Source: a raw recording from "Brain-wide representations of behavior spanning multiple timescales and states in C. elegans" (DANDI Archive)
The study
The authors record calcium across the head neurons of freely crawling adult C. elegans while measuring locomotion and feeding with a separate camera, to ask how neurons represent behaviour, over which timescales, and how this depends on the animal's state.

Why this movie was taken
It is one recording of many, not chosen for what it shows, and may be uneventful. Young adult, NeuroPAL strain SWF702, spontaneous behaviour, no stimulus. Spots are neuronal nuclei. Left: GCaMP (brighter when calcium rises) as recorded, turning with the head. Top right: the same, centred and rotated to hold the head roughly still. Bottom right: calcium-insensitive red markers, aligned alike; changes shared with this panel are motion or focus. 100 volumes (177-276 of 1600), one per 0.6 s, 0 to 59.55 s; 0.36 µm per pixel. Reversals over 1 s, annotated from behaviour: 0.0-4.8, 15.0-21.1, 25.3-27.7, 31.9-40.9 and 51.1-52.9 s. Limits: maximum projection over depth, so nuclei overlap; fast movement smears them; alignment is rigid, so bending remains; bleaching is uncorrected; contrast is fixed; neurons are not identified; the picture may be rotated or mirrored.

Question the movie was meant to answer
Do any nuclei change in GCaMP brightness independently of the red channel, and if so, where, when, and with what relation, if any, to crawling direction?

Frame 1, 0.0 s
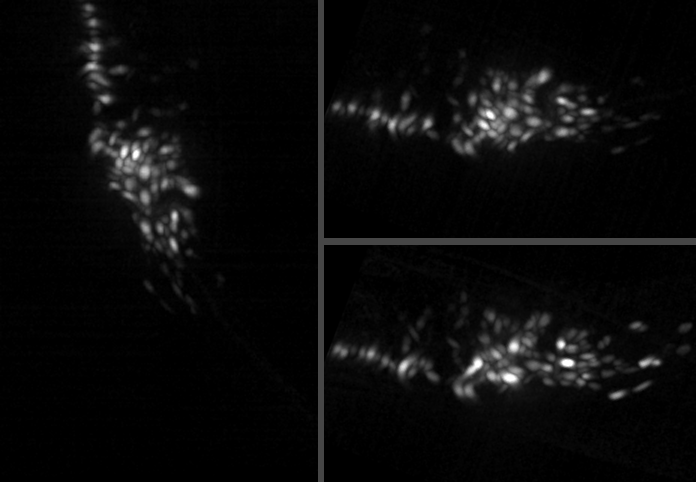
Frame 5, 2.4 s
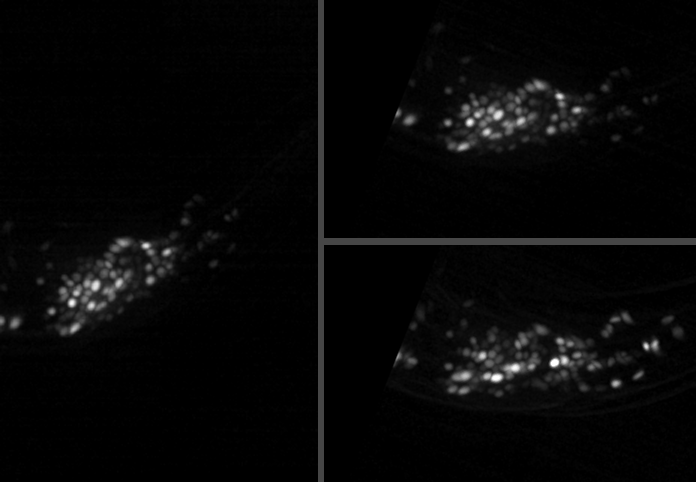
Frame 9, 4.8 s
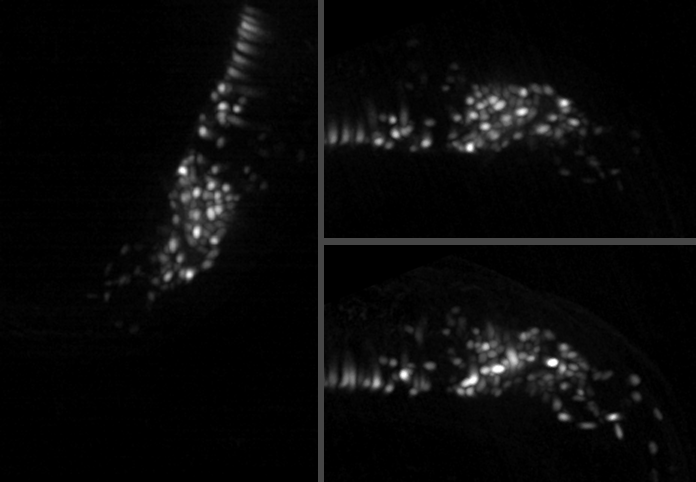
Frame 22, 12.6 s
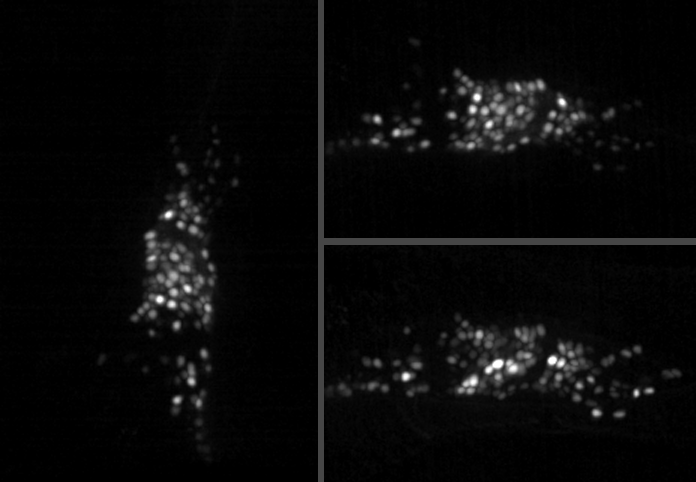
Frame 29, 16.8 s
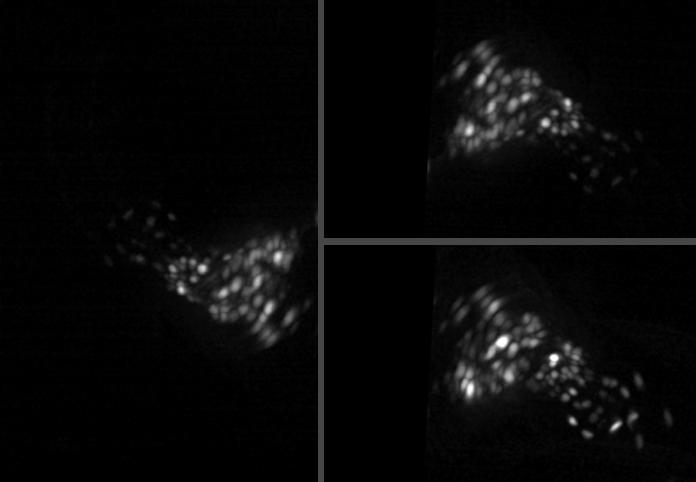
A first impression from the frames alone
An anterior nucleus peaks in the ventral turn after all five reversals, not during backing. Frames: GCaMP peaks at about 6, 23, 30, 44 and 55 s, each about 1-3 s after backing ends. Each rise is roughly twofold with much smaller red changes, and the nucleus is low or moderate during most backing. It did not rise in the equally large ventral bends near 12 s and 48 s, so head angle alone does not explain it. Inference: it may mark the post-reversal turn as a behavioural episode rather than direction or curvature. Its position, in front of the likely nerve ring, makes it worth identifying instead of assuming the usual turn neurons. Exceptions are the modest rise around 14-17 s and the sustained brightness at the end.

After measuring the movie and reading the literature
Head nucleus brightens after each of five reversals
In one crawling worm, a belly-side head nucleus brightened after five of five backward runs, clearly beyond the red control in only three, and not in two similar later bends; the matching nucleus in two other worms did not keep this timing.

When a worm stops backing up it usually swings its head to the belly side and drives off in a new direction. The first reader saw one nucleus in the front cluster peak in that phase after all five reversals. Three checks limit this. The cell could not be identified, the source paper could not be opened, and the timing repeated in 0 of 2 other worms where a matching nucleus could be followed.

In this worm GCaMP did rise after 5 of 5 reversals, 1.5 to 2.2 fold in window means, peaking 1.2 to 3.0 s after each end. But its own red rose equally after the first and nearly so after the fourth, so 3 of 5 rises clearly exceed red. Across the whole trace red explains almost none of the timing (234 of 238 units remain), and 0 of 95 time shifts match it. Blur, focus and overlap in the projection could have produced events 1 and 4 but hardly the other three.

The nucleus is not silent in backing: it is bright at the start of the second and fourth reversals, and also in the last seconds without a turn. Nor is it unique: 14 of 212 overlapping sample places, some on this nucleus, rise after all five reversals. It may be one member of a wider change, and it was picked from many.

The key contrast survives in small numbers. Two later forward bends with similar angle and heading change gave no rise (2 of 2). A model from head swings alone predicts the trace as well as a post-reversal window on held-out data (R2 0.23 and 0.22), yet wrongly predicts rises in both bends. So swing phase is not enough, but 'episode rather than movement' rests on two controls.

In one other worm small rises followed 3 of 3 reversals, not better than shifts (p=0.105); in the other 0 of 2, with activity inside reversals. Both had a heat pulse, so state is a possible but untested reason. Three movies could not be matched.

Position suggests RMEV, whose cell body is ventral and whose activity goes with head bending. In immobilised worms RMEV oscillates with SMDV, which peaks at ventral post-reversal turns. SMDV, RMDV and RIV are known in ventral turns. A ventral head motor neuron doing so is close to expected. Identity, cause and mechanism are untested.

Verdict: a real GCaMP signal in one animal, of a known kind, mixed with head-swing phase and forward state, and not shown to be general.

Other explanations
(a) Head-swing phase delayed by calcium kinetics. For: lagged heading rate alone has held-out R2 0.23, as good as the post-reversal window (0.22; both 0.27), correlation -0.5 to +0.5 across lags; leaky bend gated by forward movement r up to 0.39. Against: it falsely predicts rises in 2 of 2 forward bends. 0.3 as main cause; not excluded. (b) Slow forward-active signal, as RME ramps in forward runs (PMC13246447) and is a forward cluster (PMC13661047). For: sustained at the end, high at reversal onsets. Against: falls during runs at 7 to 12 and 44 to 50 s. 0.2. (c) Motion, focus or overlap. For: red follows in events 1 and 4; projection. Against: red does not in events 2, 3 and 5; removing red leaves 234 of 238 of the effect; bulk flat (r 0.03). 0.1 overall, higher for events 1 and 4. (d) Chance and selection: chosen from about 100 nuclei, five events, no repeat, and other places pass the same test. 0.2. (e) Another ventral anterior cell (URAV, URYV, RIP): compatible, untested. (f) A brain-wide change at reversal ends, of which this nucleus is one member: supported by 14 of 212 places. Rivals overlap, so probabilities need not sum to one.

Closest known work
Nearest: PMC7014571 (opened, passages): RMEV, SMDV and VB01 oscillate together in immobilised worms; SMD calcium peaks at reverse-to-forward transitions, SMDV in ventral turns. Same: post-reversal ventral-turn peak. Differs, and what is left as new: one unidentified ventral nucleus with this timing in one moving worm. PMC13246447 (opened, passages): SMDV, RMDV and RIV in ventral turns, averages at reversal ends, RME ramps in runs; no RMEV at turns in passages read. PMC4854516 (opened, passages): RMEV correlates with head bending; reversal and turn frames excluded from its locomotion scoring. PMC13661047 (opened, passages): RME forward cluster. PMC9882198 (opened, passages): same platform, nothing on this. PMC3614513 and PMC6062986 (not opened): escape turns and GABA neurons.

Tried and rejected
Clipped red neighbour as focus reference. Bend models: instantaneous r about 0.1, leaky up to 0.23, forward-gated leaky up to 0.39, lagged up to 0.27; held-out bend lags R2 -0.09 and forward-gated bend -0.13. Reversal-only lags: R2 -0.06, leaky reversal r -0.41. Dorsal partner as antiphase RMED: r -0.02, box follows its own red (0.63), uninformative. Peak folds replaced by window means. Other three movies not matched.

